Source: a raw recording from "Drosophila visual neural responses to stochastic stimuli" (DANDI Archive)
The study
The authors image neurons of the motion-detection circuit in the optic lobe of living fruit flies viewing visual stimuli, and manipulate single input cell types to ask how input timing sets the speed tuning of motion detection. T4 responds to moving light edges, T5 to dark edges; T4 receives excitation from Mi1 and Tm3 and inhibition from Mi4 and CT1.

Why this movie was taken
It is one of many recordings across genotypes, including controls with no manipulation. Here, in a female, tetanus toxin blocks synaptic output of Mi4 (T4T5_GC6f_Mi4_TNT). T4 and T5 carry GCaMP6f (brighter when calcium rises), imaged by two-photon at 930 nm. Left: fluorescence, fixed contrast. Right: dF/F against each pixel's 25th percentile in the clip, -39.6% (black) to +528% (white), dim pixels damped. The clip covers 0 to 59.69 s in 195 frames, about 0.31 s apart, each averaging 4 raw frames (raw 1-780 of 12762; 13 Hz assumed, the series header says 3 Hz). Frames appear already motion-corrected; black margins or jumps may remain. Stripes or uniform flicker are probably stray stimulus light. Stimulus content and timing, and scale, are not stored; the view may be rotated or mirrored. The clip was not chosen for its content and may be uneventful.

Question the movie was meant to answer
Does calcium in T4 and T5 change during the session when Mi4 output is blocked, and if so where and when?

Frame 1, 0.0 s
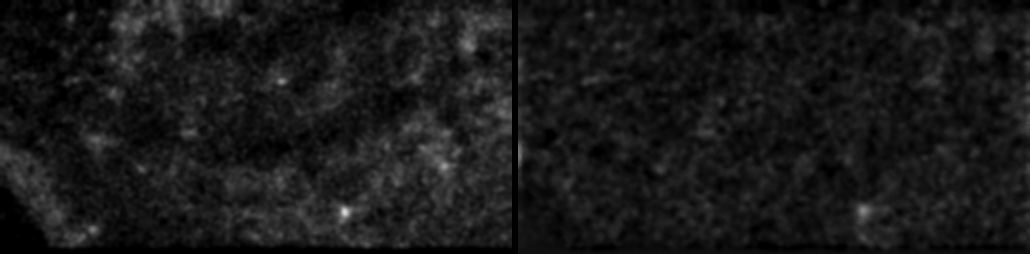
T4 and T5 are the fly's first strongly direction-selective neurons in these pathways, and here they are mostly quiet, apart from one small active site. Work in other flies shows that T4 dendrites lie in medulla layer 10 and T5 dendrites in the first lobula layer. Both send axons into the lobula plate, where four layers each carry one direction of motion. A T4 cell compares signals from neighbouring points in space: fast Mi1 and Tm3 excitation meets inhibition from Mi4 and CT1, offset in position and time. GABAergic Mi4 is slow and sustained, so it probably helps suppress motion in the non-preferred direction and set the preferred speed. Tetanus toxin cleaves synaptobrevin and so blocks Mi4 release, testing what T4 computes without it; T5 lacks major Mi4 input and should be affected less.

GCaMP6f fills faint, granular neuropil in broad bands separated by darker tissue, probably lobula plate layers or neighbouring T4/T5 arbors, though this frame cannot assign them. Calcium is near baseline across nearly all of it. The exception is a compact spot in the lower band, bright and raised in dF/F, perhaps a single axon terminal or varicosity. Losing Mi4 output has therefore not left the population visibly overactive at this moment, but with stimulus timing unknown, the spot cannot be called a visual response.

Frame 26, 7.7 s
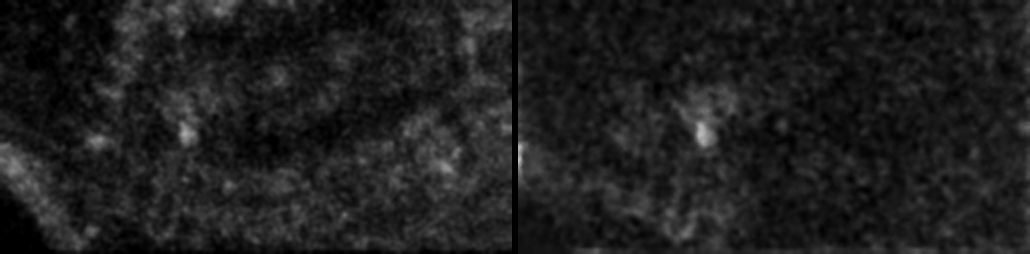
T4 and T5 calcium rises in brief, local events that visit different arbors, while most of the neuropil stays near baseline. The terminal-like spot seen at the start gives way to a burst at 0.3 to 0.9 s: a thick process in the far upper neuropil, a V-shaped arbor at the border of the upper neuropil and weaker sites across the field rise together, and most are dim by about 2 s. The population is then nearly quiet, with only weak local signals, until a row of small sites and a short neurite far along the lower band light up at 6.2 s for less than a second. The V-shaped arbor returns from 7.4 s and reaches a strong, compact peak at 7.7 s, higher than in the first burst. A hazy halo and faint thread-like processes rise with it, so probably several neighbouring neurites are active, not one varicosity alone.

The joint burst suggests a shared input, perhaps a change on the screen; the later scattered sites fit retinotopic cells driven as an edge crosses small receptive fields, or spontaneous activity. Blocking Mi4 has not produced sustained calcium elevation here. In an unblocked fly carrying the Mi4 driver, T4/T5 are likewise almost silent from about 1 to 7 s, but one fly of each kind cannot show whether tuning differs.

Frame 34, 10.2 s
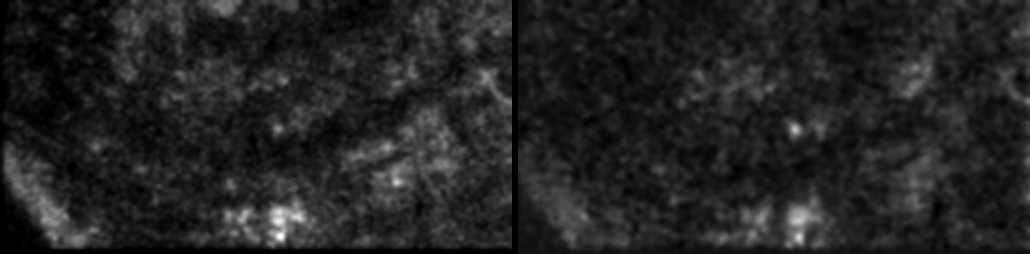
T4 and T5 calcium now moves along the neuropil in an orderly way, rather than appearing at unrelated sites. The spot that peaked at 7.7 s stays bright at 8.0 s and fades unevenly by about 9.5 s. In the lower band, weak activity strengthens by 8.6 s, then shifts progressively along the band, away from the bright tissue edge. By 10.2 s it is concentrated in a strong cluster of terminal-like spots, while the sites first active there have dimmed. A separate spot in the upper neuropil appears by 9.8 s, also displaced in that direction, and weaker patches follow still farther along at 10.2 s. The strip of tissue at the edge joins in, reaching about twice its resting fluorescence by 8.6 s, so it is probably active neuropil rather than a passive border.

This sequence fits an edge crossing the retinotopic map and recruiting neighbouring columns in turn, more than the scattered activity described earlier. In a second Mi4-blocked fly, T4/T5 activity also begins about 8 s into its recording, which favours a timed stimulus over spontaneous activity. Each lower-band site still recovers within seconds, so Mi4 block leaves local, transient responses here, though T4 cannot yet be separated from T5.

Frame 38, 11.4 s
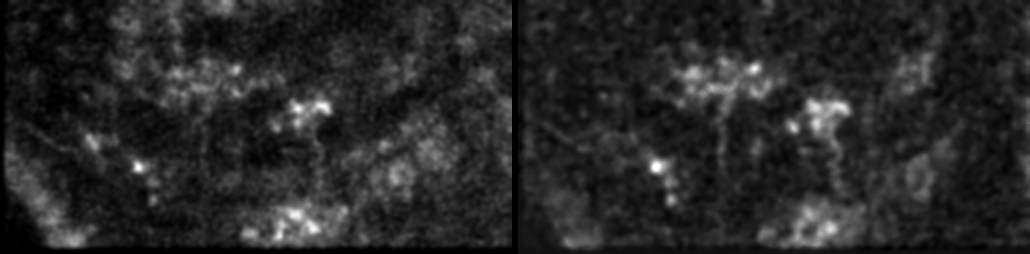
T4/T5 calcium now fills recognisable arbors together with the neurites that feed them. In the upper neuropil, weak patches build from 10.5 s into two strong, branched clusters by 11.4 s, the second beside a compact spot that stays active throughout. From each, a thin process extends toward the lower band, so calcium probably rises in whole neurites, including the axon stalks that connect arbors to the rest of the cell. The lower cluster stays active and widens slightly along the earlier direction.

Near the bright tissue edge, a thin fibre and a varicosity light up at 11.1 s; by 11.4 s the strongest signal lies at beads farther along. That lag is too slow for simple electrical spread, so different neurites or a small focal shift are likelier.

The dim background, which probably carries stray stimulus light, begins to rise in this interval, as it does at the same time in an unblocked fly, where it also shows in empty space outside the tissue. The screen is therefore probably brightening, which would favour T4 as the active cells. The upper clusters light on the edge side of sites already active, so different bands may follow the same edge at different lags, or several edges may be present. The unblocked fly also becomes broadly active in this part of its recording, so such recruitment does not require Mi4 block.

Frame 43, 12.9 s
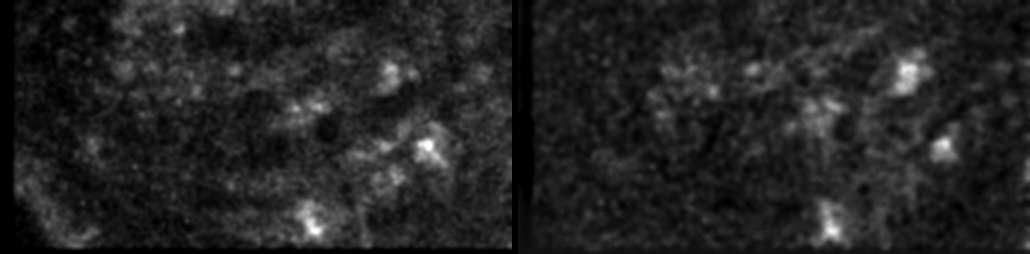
T4/T5 activity again passes from arbor to arbor, away from the bright tissue edge. The branched cluster in the upper neuropil peaks at 11.7 to 12.0 s and has lost about two-thirds of its signal by 12.6 to 12.9 s. Its neighbour fades more gradually, while a site farther along strengthens through the interval and is brightest so far at 12.9 s. In the oblique lower band, a faint strand at 11.7 s gives way to two strong patches by 12.3 s, and by 12.9 s the farther one dominates. This handoff in both bands revives the edge-crossing reading, and because the background light is still rising, a bright edge filling the screen is the likeliest drive. T4 would then be the main responder.

The first cluster's stalk disappears by 11.7 s, just as its arbor brightens. A thin neurite may clear calcium faster, but fibres near the tissue edge also come and go, so a small focal shift could explain both.

The fall within about a second suggests that calcium clearance remains effective, and that drive ends promptly, despite Mi4 block.

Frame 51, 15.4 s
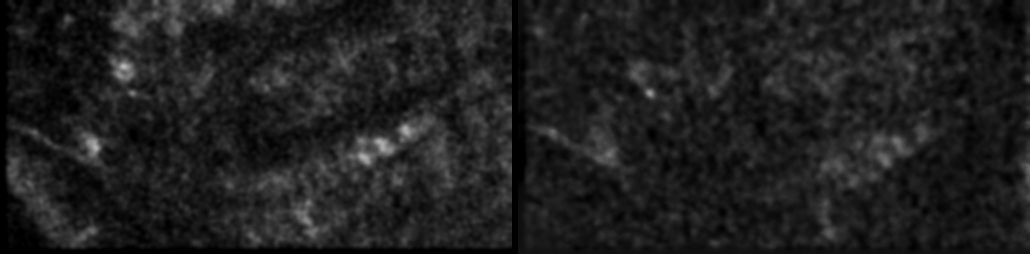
T4 and T5 calcium returns toward baseline as this wave of activity ends without clearly recruiting arbors farther along. The far upper cluster peaks at 13.2 to 13.5 s, then dims in place and is nearly gone by 15.1 s. The far lower-band patch dips at 13.2 s, is strong again at 13.5 s and is nearly gone by 14.5 s, while the lowest patch shrinks to a faint process. Once past their peaks, these arbors empty over one to one and a half seconds, in line with the recovery I described at 12.9 s. The strongly active area halves in about 1.5 s here and about 1.3 s after the corresponding wave in an unblocked fly, so nothing here points to slower recovery without Mi4. The background light has stopped rising, so the edge has probably finished crossing the screen.

By 15.4 s, a row of terminal-like beads stands out in the lower band, while the thin fibre and varicosity return near the tissue edge. The beads are bright but rise only modestly in dF/F, and the tissue has shifted sideways, so brain movement may be bringing neurites into focus. Weak new activity remains possible.

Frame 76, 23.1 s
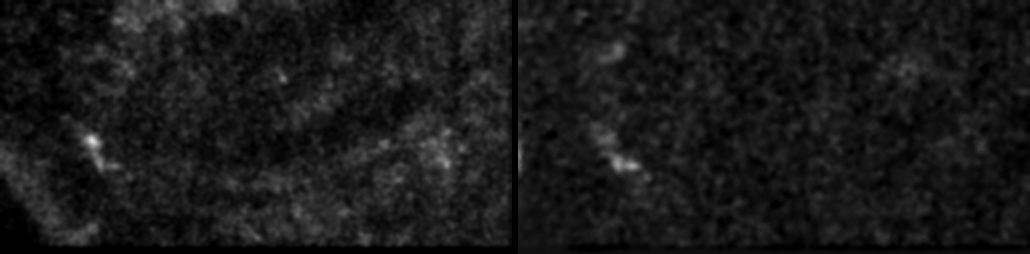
T4/T5 calcium rises across spatially separate arbors, then activity switches to the tissue-edge side. The lower-band beads stay active, with dips, through about 18.5 s and fade by 19.1 s while the nearby-edge fibre remains sharp, so they probably carried real calcium, and my focus explanation at 15.4 s was too cautious for them. Farther along that band, a weak patch at 17.8 s is followed by a strong rosette of terminal-like spots from 20.6 s, brightest near 21.2 s; two upper-neuropil arbors join by 21.8 s. By 23.1 s these sites have largely faded, and the varicosity with a short process near the edge is strongest.

The beads and rosette are isolated events while the background light is steady and high, so they need not mark a moving edge. The background starts to fall at about 22 to 23 s, as the near-edge sites light up, and it falls at the same time in an unblocked fly. The screen is therefore probably dimming, and this new activity may be T5 answering a dark edge. The thin fibre disappears before the varicosity brightens, so they may belong to different neurites, or focus may have changed there. The beads' signal lasts seconds, perhaps from prolonged or repeated input; a link to Mi4 block is not shown.

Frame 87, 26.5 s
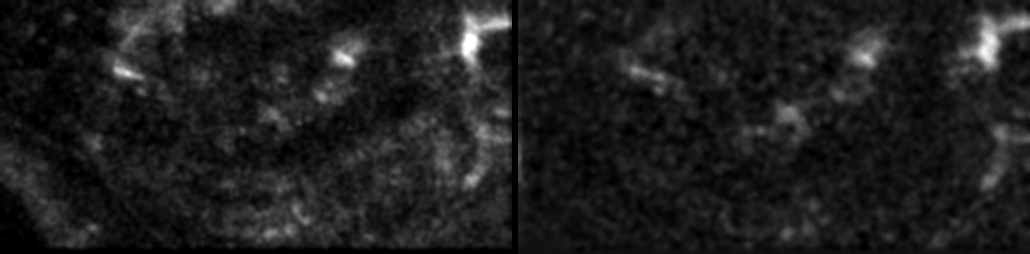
T4/T5 calcium again shifts away from the tissue edge, now along several parallel tracks. The process beside the varicosity is active along more of its length at 23.7 s; a compact lower-band cluster then lights up farther along, peaks around 24.3 to 24.6 s and largely fades by 25.2 s. Along the inner border of the upper neuropil, weak activity from 24.3 s moves to a stronger patch by 25.8 s. A row of arbors above it appears at 24.6 s, and one of these dims, then brightens again by 26.5 s. Parallel tracks could be different lobula plate layers, but layers cannot be assigned here.

The strongest response is at the far end, where a branched neurite switches on abruptly at 24.9 s, dips, and then builds steadily to a much higher level by 26.5 s. GCaMP6f rises faster than this second climb, so input probably continues or adjacent neurites join.

The background light falls as this shift begins, and the tissue-edge strip that lit up with the brightening near 8.6 s now stays dim. A dark edge driving T5 is therefore a likely cause. Activity persists nearer the edge and the far neurite starts before the intermediate arbors have finished, so repeated or multiple edges fit better than one sweep. An effect of Mi4 block still cannot be isolated.

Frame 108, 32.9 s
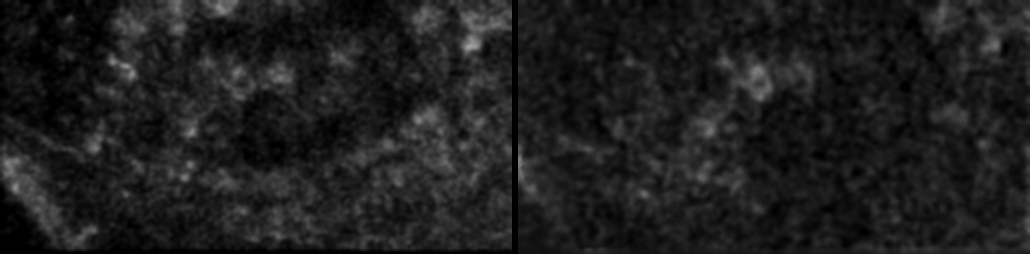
T4/T5 calcium first peaks at the far end of the field, then moves back toward the tissue edge, reversing the direction of several earlier sweeps. The far branched neurite is strongest at 26.8 to 27.1 s, and an arbor in the far lower neuropil joins from about 27.7 s, which completes the outward shift. In the upper neuropil, the arbor bright at 26.5 s stays active to about 30 s as its neighbour nearer the edge peaks at 29.5 to 29.8 s, and by 32.9 s the strongest site is nearer still. The lower band follows the same order: a central patch active from 28.6 to 30.5 s weakens, then terminal-like spots light up on its edge side at 32.0 s. An edge moving the opposite way across the retinotopic map could do this. Opposite directions should drive different T4/T5 subtypes, but these arbors cannot be assigned to layers. The background light is low and steady, so a change on the screen is not evident during this slow return.

The far neurite falls sharply by 27.7 s, is weak at 30.2 s and is active again at 31.1 to 32.3 s. That pattern suggests repeated input rather than one slow decay, though Mi4 block cannot be named as the cause.

By 32.9 s a dark, rounded gap and altered texture suggest a focal shift, so the latest handoff is less certain.

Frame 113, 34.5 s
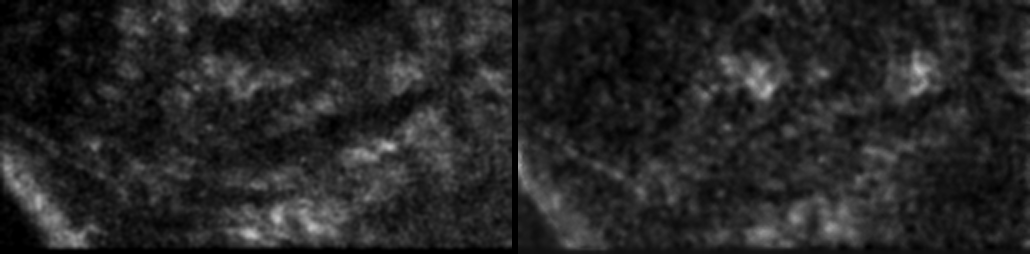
T4/T5 calcium stops progressing toward the tissue edge and reappears in arbors on the far side. The upper-neuropil arbor and a smaller patch on its edge side peak together at 33.5 s; the patch is the V-shaped arbor that peaked at 7.7 s. It then fades by 34.2 s, while the larger arbor stays active to 34.5 s. Meanwhile, a far upper arbor emerges at 33.8 s and fills out by 34.2 s, as a beaded strand along the lower band brightens and then weakens. The lowest neuropil goes from one small spot at 33.5 s to a broader row of patches.

Nearly simultaneous recruitment of separate bands suggests a new edge driving different T4/T5 groups, rather than the reversed sweep continuing. The tissue-edge strip again reaches about twice its resting level by 34.5 s, as it did near 8.6 s, and the background light is starting to rise. The strip stayed dim when the screen darkened near 24 s, so it probably holds neurites excited by brightening, perhaps T4 dendrites, rather than tissue moved into view. A matching burst about 34 s into an unblocked fly's recording also points to the stimulus. The central dark gap closes, so movement may still contribute to the strand. Activity switches off locally, so Mi4 block has not made it uniformly sustained.

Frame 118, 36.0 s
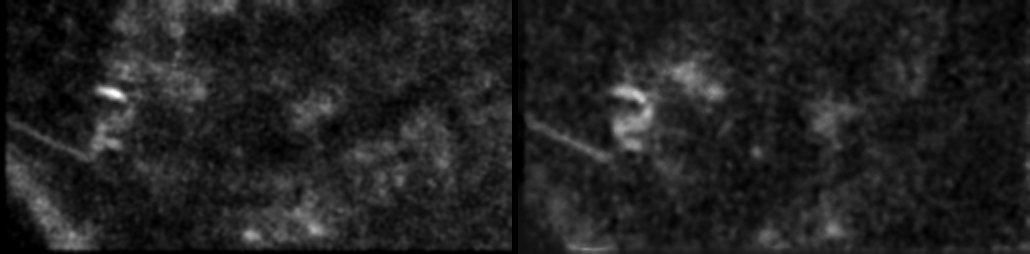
T4/T5 calcium resumes moving toward the tissue edge, so I called an end to the reversed progression too soon at 34.5 s. The far upper arbor peaks at 34.8 s and fades by 36.0 s, while a site on its edge side strengthens at 35.1 s. The nearer cluster hands activity to its edge-side neighbour, strongest at 35.4 to 35.7 s. In the earlier wave the near-edge cluster peaked first, at 11.7 s, and the far arbor last, at 13.5 s. Upper arbors in the same places are thus recruited in the opposite order while the background light is again rising, which fits a bright edge now moving the other way. Overlapping T4 subtypes with opposite preferences could explain why the same places answer both sweeps; incomplete direction selectivity could too. The lowest patches peak at 34.8 to 35.1 s, then decline.

By 36.0 s a hooked neurite stands out beyond the active cluster, with a thin fibre leading up to it, faint at 35.7 s. They may be one axon and its terminal, which weakens my 23.1 s suggestion of separate neurites. However, a focal shift may have brought them into view, with or without a calcium rise. Mi4-blocked flies still show local, transient activity here.

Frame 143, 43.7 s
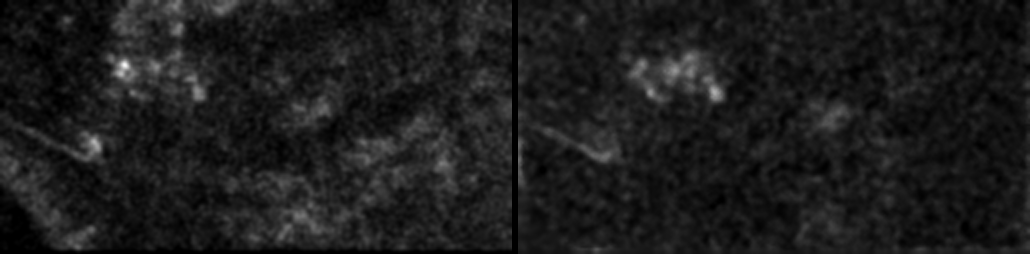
T4/T5 calcium falls close to baseline, then returns mainly in upper arbors near the tissue edge that were active before. At 37.2 s the strongest calcium lies in a varicosity at the end of the thin fibre and in paired spots in the upper cluster; both weaken by 38.5 s. By 40.0 s the field is almost quiet except for one spot at the cluster's inner end. That spot strengthens at 41.2 s, and after a dip at 42.5 s a row of terminal-like spots is active by 43.7 s. The lower bands stay mostly quiet. Repeated local input fits this better than an edge sweeping across the map, though spontaneous activity is possible.

The hook seen at 36.0 s does not persist, so it was probably separate neurites blurred together by movement. The fibre does run into the varicosity at 43.7 s, supporting one axon with its terminal, although its reappearance may partly reflect focus. The near-silence at 40.0 s shows that Mi4 block does not leave these cells continuously active.

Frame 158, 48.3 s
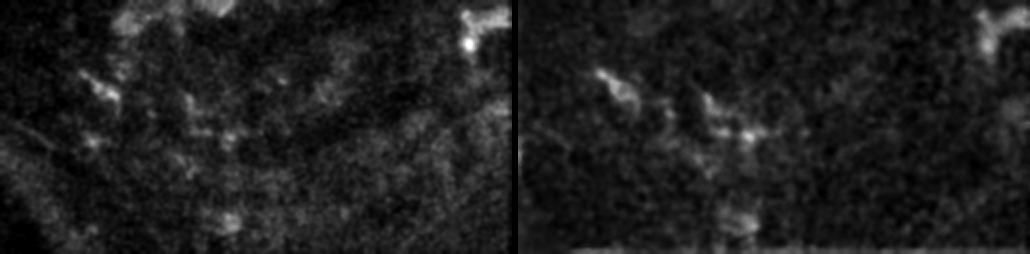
T4/T5 calcium subsides to a second near-quiet period, then returns rapidly in a different set of arbors. The upper row near the tissue edge dims in place from 43.7 s to about 46.8 s, slower than GCaMP6f decay alone would usually take, so weak input probably lingers. Meanwhile a short neurite far along the lower band is bright at 45.2 to 45.8 s and almost gone by 46.2 s, showing that activity can also end abruptly.

Faint processes between the bands at 46.8 s precede strong terminal-like spots on their edge side at 47.4 s. By 48.3 s these give way to a beaded strand, with a neurite nearer the edge and a lowest-neuropil patch also active. This order runs toward the tissue edge while the background light is falling, so a dark edge and T5 are plausible. At the previous dimming, near 24 s, the shift ran away from the edge, so the two dark edges may have moved in opposite directions. A far upper arbor switches on by 48.0 s, which a single sweep does not explain; it also lit up in that earlier dimming, so it is unlikely to be movement alone.

With Mi4 blocked, silence still gives way to sparse, local recruitment.

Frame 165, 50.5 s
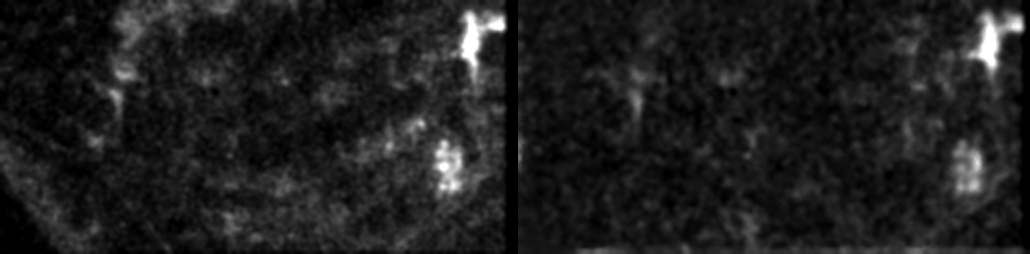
T4/T5 calcium drains from the near-edge and central arbors and strengthens in a few far arbors. The neurite near the tissue edge peaks at 48.6 s, just as a rosette of terminal-like spots appears in the central upper neuropil and patches light at the far margin. Most of this fades by 49.2 s, and by 49.8 s the far upper arbor dominates, with the rosette only weakly active. The far arbor, active since 48.0 s, climbs from 49.2 s to a peak at 50.2 s, filling a thicker process with a thin extension, while a dense cluster of terminal-like spots lights below it by 50.5 s.

Activity thus ends up away from the tissue edge, but the simultaneous start and the lull elsewhere argue against one continuous sweep; separate or renewed inputs fit better. The same far arbor also strengthened after the previous dimming of the background light, at 24.9 to 27.1 s, so it probably responds to that part of the stimulus again. The lower cluster appears so abruptly that focus may contribute. Mi4 block still leaves strong activity spatially confined here.

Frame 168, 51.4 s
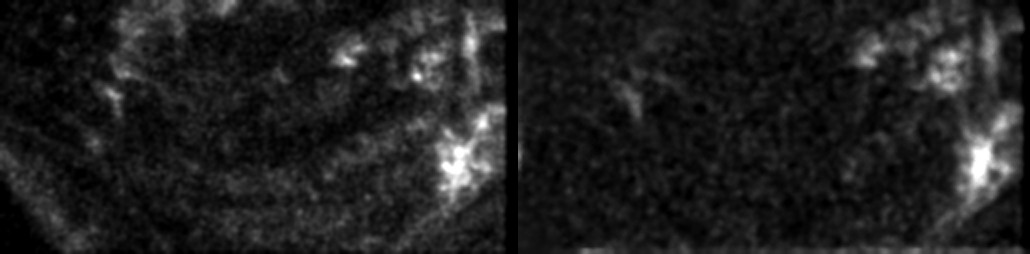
T4/T5 calcium switches between neighbouring far arbors. The far upper arbor drops from its peak at 50.5 s to a weak process by 51.4 s, so its strong drive ends promptly. Two upper-neuropil patches on its edge side appear at 50.8 s. The one nearer the edge strengthens last, and by 51.4 s a ring-like cluster of terminals between them and the far arbor is brightest. That mixed order argues against a single sweep. Different T4/T5 subtypes or several edges could produce it.

The lower cluster's terminal-like spots dim at 50.8 s. A larger, branched arbor then brightens in the same place through 51.4 s, along with a side branch and a thin process running along the neuropil margin. Overlapping neurites active in turn probably explain this. The neurites near the tissue edge stay steady, so a field-wide focal shift is unlikely, and calcium explains the later rise better than the focus effect I raised at 50.5 s. With Mi4 blocked, activity remains confined to a few arbors.

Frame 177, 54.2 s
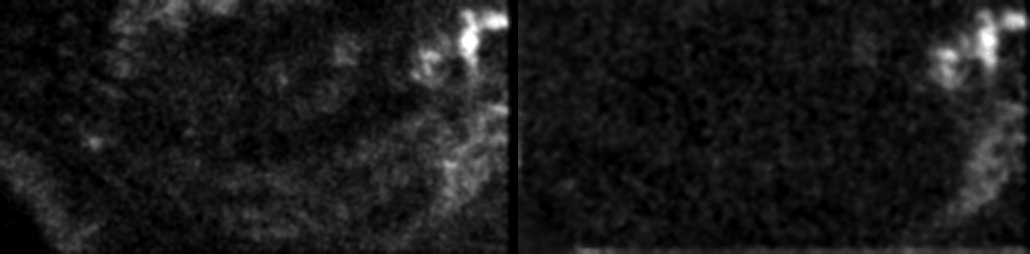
T4/T5 calcium withdraws from most of the field and concentrates in two neighbouring far upper arbors. The lower branched arbor loses most of its signal between 51.4 and 52.3 s, leaving a diffuse elevation along the neuropil margin, and the neurite near the tissue edge also fades. Meanwhile, the far upper process brightens strongly by 52.3 s, so its earlier fall was a pause or focus change, not the end of drive I described at 51.4 s.

That process and the ring-like terminal cluster then dip together at 52.9 s and are strong again by 54.2 s. A faint bridge at 52.9 to 53.2 s suggests that they may share a neurite, though common input would also link them. Sharper lower strands at 52.9 s mean a small focal shift may contribute to the dip. The upper patch on their edge side stays active until 53.5 s, then fades as they strengthen. Renewed local input fits better than a sweep; Mi4 block still leaves most arbors quiet.

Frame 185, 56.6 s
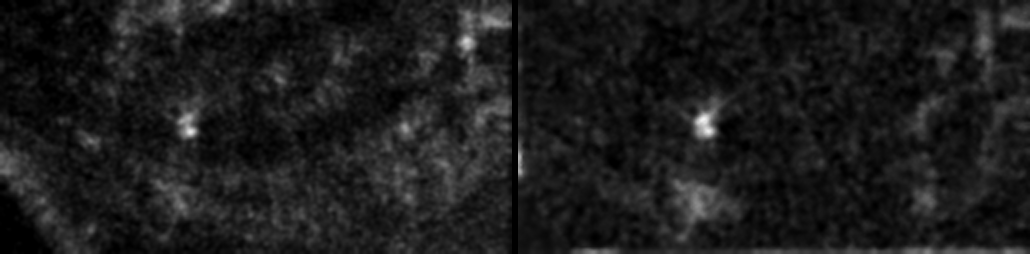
T4/T5 calcium drains from the far upper arbors into a third near-quiet period, then reappears at a distant site nearer the tissue edge. The far process and its ring-like neighbour dim together at 54.5 s and are weak by 55.1 s, a fall fast enough to suggest that their drive ended promptly. Both partly return at 56.3 s and dim again by 56.6 s. The diffuse signal along the neuropil margin rises and falls with them, and a thin fibre near the edge appears only at 56.3 s, so a focal shift may explain this brief return. Their joint timing is therefore weaker evidence for a shared neurite than I suggested at 54.2 s.

At 56.6 s, a compact terminal-like spot with thin processes lights up between the bands, with a hazier patch in the lowest neuropil below it. Both were absent at 56.3 s; GCaMP6f can rise this fast. The spot is the V-shaped arbor that peaked at 7.7 s and 33.5 s, each time at the start of a wider wave, so its return after about the same interval is more likely another timed response than movement. Mi4-blocked flies again show quiet followed by sparse activity.

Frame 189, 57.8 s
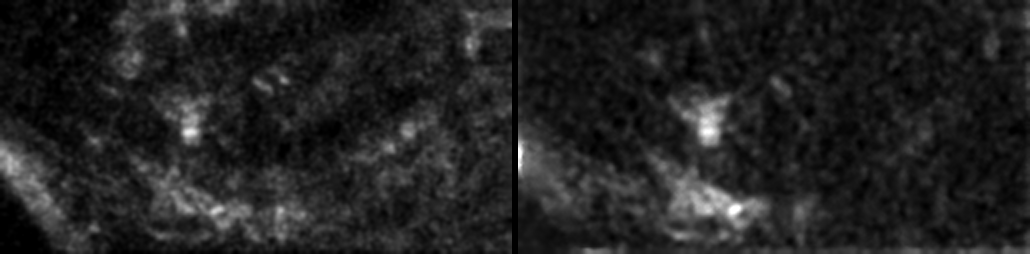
T4/T5 calcium builds at both sites that lit up at 56.6 s, recruiting more of each arbor rather than passing to a neighbour. The terminal-like spot between the bands dims at 56.9 s, then strengthens through 57.8 s as a broader, V-shaped set of processes brightens beside it, probably its own branches or adjoining neurites.

In the lowest neuropil, the hazy patch extends away from the tissue edge by 57.2 s, and a varicosity within it emerges at 57.5 s and is brightest at 57.8 s. The original patch stays active, so neighbouring columns may be joining under overlapping input, rather than a single edge moving on. The tissue-edge strip also brightens to about twice its resting level, as it did near 8.6 s and 34.5 s. Because it has risen in both earlier brightening waves but not when the screen dimmed, calcium in neurites driven by brightening explains it better than movement.

The far arbors fall quiet meanwhile, so with Mi4 blocked, activity remains confined to a few places.

